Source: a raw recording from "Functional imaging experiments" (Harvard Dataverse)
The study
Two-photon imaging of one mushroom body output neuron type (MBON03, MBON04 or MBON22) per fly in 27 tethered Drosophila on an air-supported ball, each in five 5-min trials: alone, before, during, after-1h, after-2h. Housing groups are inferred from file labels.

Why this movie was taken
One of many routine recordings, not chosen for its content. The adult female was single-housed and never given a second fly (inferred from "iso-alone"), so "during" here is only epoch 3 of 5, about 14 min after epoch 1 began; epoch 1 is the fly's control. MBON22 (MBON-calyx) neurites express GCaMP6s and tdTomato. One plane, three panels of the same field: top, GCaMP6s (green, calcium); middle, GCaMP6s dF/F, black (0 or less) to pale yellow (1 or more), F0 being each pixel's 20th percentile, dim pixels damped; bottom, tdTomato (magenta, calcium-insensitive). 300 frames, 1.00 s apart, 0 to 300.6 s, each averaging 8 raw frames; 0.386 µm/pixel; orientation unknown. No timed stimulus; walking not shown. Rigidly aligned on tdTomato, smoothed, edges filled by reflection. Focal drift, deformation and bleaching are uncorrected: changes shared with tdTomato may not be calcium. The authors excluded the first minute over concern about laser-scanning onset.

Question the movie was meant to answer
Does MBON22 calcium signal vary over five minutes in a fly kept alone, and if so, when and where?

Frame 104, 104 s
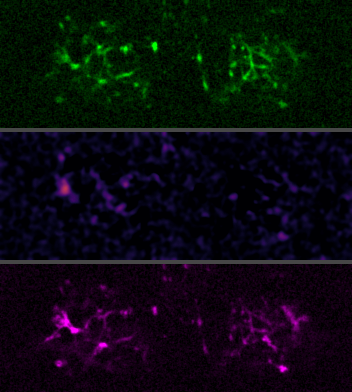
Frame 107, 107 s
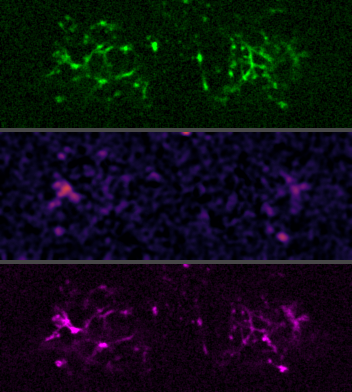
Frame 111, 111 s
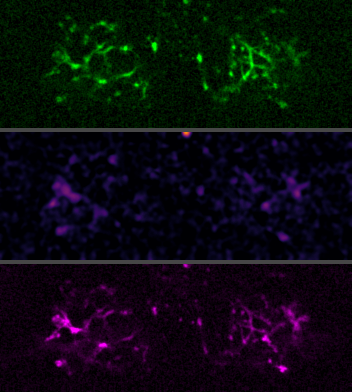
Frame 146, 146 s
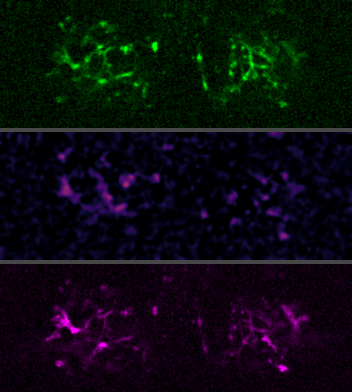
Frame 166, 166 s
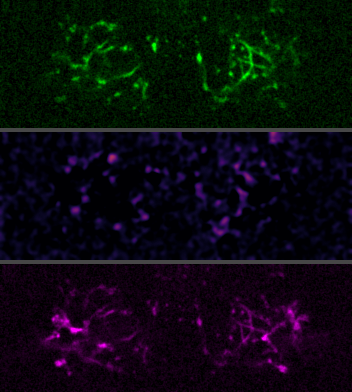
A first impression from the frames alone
The labelled neurites split into a fluctuating lateral set and a steady central set, so the driver may label two compartments or two cell types. In the frames, lateral branches strong in tdTomato but weak in GCaMP6s rise around 107, 112, 137, 214 and 291 s. The central branches, bright in GCaMP6s, stay near baseline at those times. My earlier measurements put the lateral GCaMP6s to tdTomato ratio at about a quarter of the central ratio, with central change under a tenth. One neuron could hold a different calcium level in different parts of its arbor, but a second labelled cell type fits equally well. In that case averaging the whole field as 'MBON22' would mix two signals. The background does not mention such a split.

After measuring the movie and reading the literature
Two separate signals within "MBON22" neurites
In the one fly checked, in 5 of 5 recordings, the neurites recorded as a single fly-brain neuron type fall into a set that fluctuates together on both sides of the brain and a set that does not follow it, so a whole-field average mixes two signals; whether they belong to one or two cell types is untested.

What produces the split could not be tested: that needs single-cell labelling or a three-dimensional trace, and only one fly was available. The split itself holds in 5 of 5 epochs of that fly.

MBON22 carries signals out of the mushroom body calyx. Published anatomy gives one cell per hemisphere, with terminals in the crepine on both sides. The two mirror-image arbors near the midline fit that zone (inference).

Dividing GCaMP6s by tdTomato gives two main groups: lateral branches and outlying puncta with a low ratio, and a central beaded network about three to five times higher. In all five events the first reader named, lateral ratio rose on both sides, by 54-69%, while central ratio stayed within 9% of baseline and lateral tdTomato within about 6%. These are calcium rises by that test, not focus changes. The 167 s flash is movement in depth.

Seeding with only the outermost pixels of the opposite hemisphere, chosen by position and not ratio, recovered the groups with AUC 0.92-0.97 in 5 of 5 epochs. With a ratio-defined lateral seed, tdTomato gave chance. Lateral signals correlate across the midline at 0.93-0.98 after detrending, central signals at 0.60-0.86. Same-side lateral and central signals correlate no better than circularly shifted traces in 10 of 10 comparisons. Absence of detected coupling is not proof of none: the slope of central on lateral change was -0.003 to 0.048, but its upper bound reached 0.18 in epoch 5, and the interval excluded zero in the main movie.

Several results weaken a clean division. A central seed separates the groups less well, worst in the main movie (AUC 0.64). Intermediate ratios make up 14-20% of pixels and most are not beside both groups. Clustering is poor in epoch 5. The central set also moves by about 10%, so 'steady' overstates it.

I favour a second labelled cell type (about 65%), because separate lateral pieces share one ratio and, when the brain moves in depth, a thick continuous low-ratio process enters from the side. Extra cells that appear with some reporters are documented for other split-GAL4 lines, making this a new case of a known kind. Compartments within MBON22 remain possible (about 25%).

The practical point stands for this fly: whole-field ratio correlates with the lateral signal at 0.68-0.92 and the central at 0.33-0.77, changing weight between epochs. Whether the authors' masks avoid this is unknown; no source paper was found.

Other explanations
1. One cell type with two compartments, e.g. trunk and terminals (about 25%). For: intermediate ratios, contact between classes, thick lateral processes. Against: 3- to 5-fold ratio step and no detected shared dynamics. Near-saturated calcium in terminals or differently targeted reporters could remove both objections; not tested. Central G/T does move by about 10%, so it is not wholly fixed.

2. The two signals are the left and right MBON22 cells, each bilateral (about 8%). For: each projects bilaterally. Against: both classes are roughly mirror-symmetric, as left and right homologues need not be. Two ratio sub-levels within the central set would suit the homologues better (BIC gain 19-300 in 9 of 10 side-epochs, -8 in one), but mixing with lateral light looks the same.

3. Motion, focus, bleaching or laser change (about 2% for lateral events). Lateral tdTomato is within 6% during events and the tdTomato seed test is at chance. Movement does explain the 167 s flash and may contribute to the small central changes, where tdTomato also shifts.

4. Red bleed-through into green may feed the low uniform lateral baseline, but cannot give the 47-69% lateral events with stable tdTomato. Bleed-through was not measured.

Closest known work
NEAREST: PMC4273437 (Aso et al. 2014a; opened, passages). MBON22 = MBON-calyx = MB-CP1, one cell per hemisphere, drivers MB622B and MB242A, bilateral crepine terminals; expression of split-GAL4 lines depends partly on the reporter, with off-target cells or other MBONs for MB005B and MB002B. Same: extra labelled cells are an ordinary possibility. Differs: anatomy only, and no extra cell reported for MB622B in the passages read. Left as new: the measured pair of uncorrelated calcium signals in recordings labelled MBON22, in one fly.

PMC4273436 (opened, passages): lists MB242A for MBON-calyx; no such split in passages read.
PMC11778931 (opened, passages): off-target and stochastic driver expression in general; MBON22 not matched.
PMC7909955 (opened, passages): lists MBON22; no such split in passages read.
PMC10945696 (opened): no match for MBON22, calyx or MB622B.
PMC7541083 (not opened; abstract): localised activity within the APL neuron, a precedent for rival 1 in another cell.

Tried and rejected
- Focus or motion behind the lateral events: rejected by tdTomato in the same mask and the tdTomato seed test.
- Slow drift behind bilateral correlation: rejected for lateral (0.93-0.98 after detrending, beyond shift nulls); for central it lowers 0.81-0.97 to 0.60-0.86, still beyond the nulls.
- Circular class definition: my first seed was itself ratio-defined, so I reran with a position-only seed; AUC 0.92-0.97.
- In-plane blur as the source of intermediate ratios: not sufficient, 25-40% near both classes.
- Processing: rigid alignment, smoothing and 8-frame averaging would blend two classes rather than create them, and hide sub-second coupling. A single plane can overlap neurites in depth and so create intermediate pixels. Fixed contrast and gamma are shared by all pixels of a channel within a movie, so cannot make classes; ratios are not comparable between epochs. About 0.1% of pixels saturate. The dF/F panel was not used.
- Repeated frames: none.
- Two late searches were not run, limit reached.

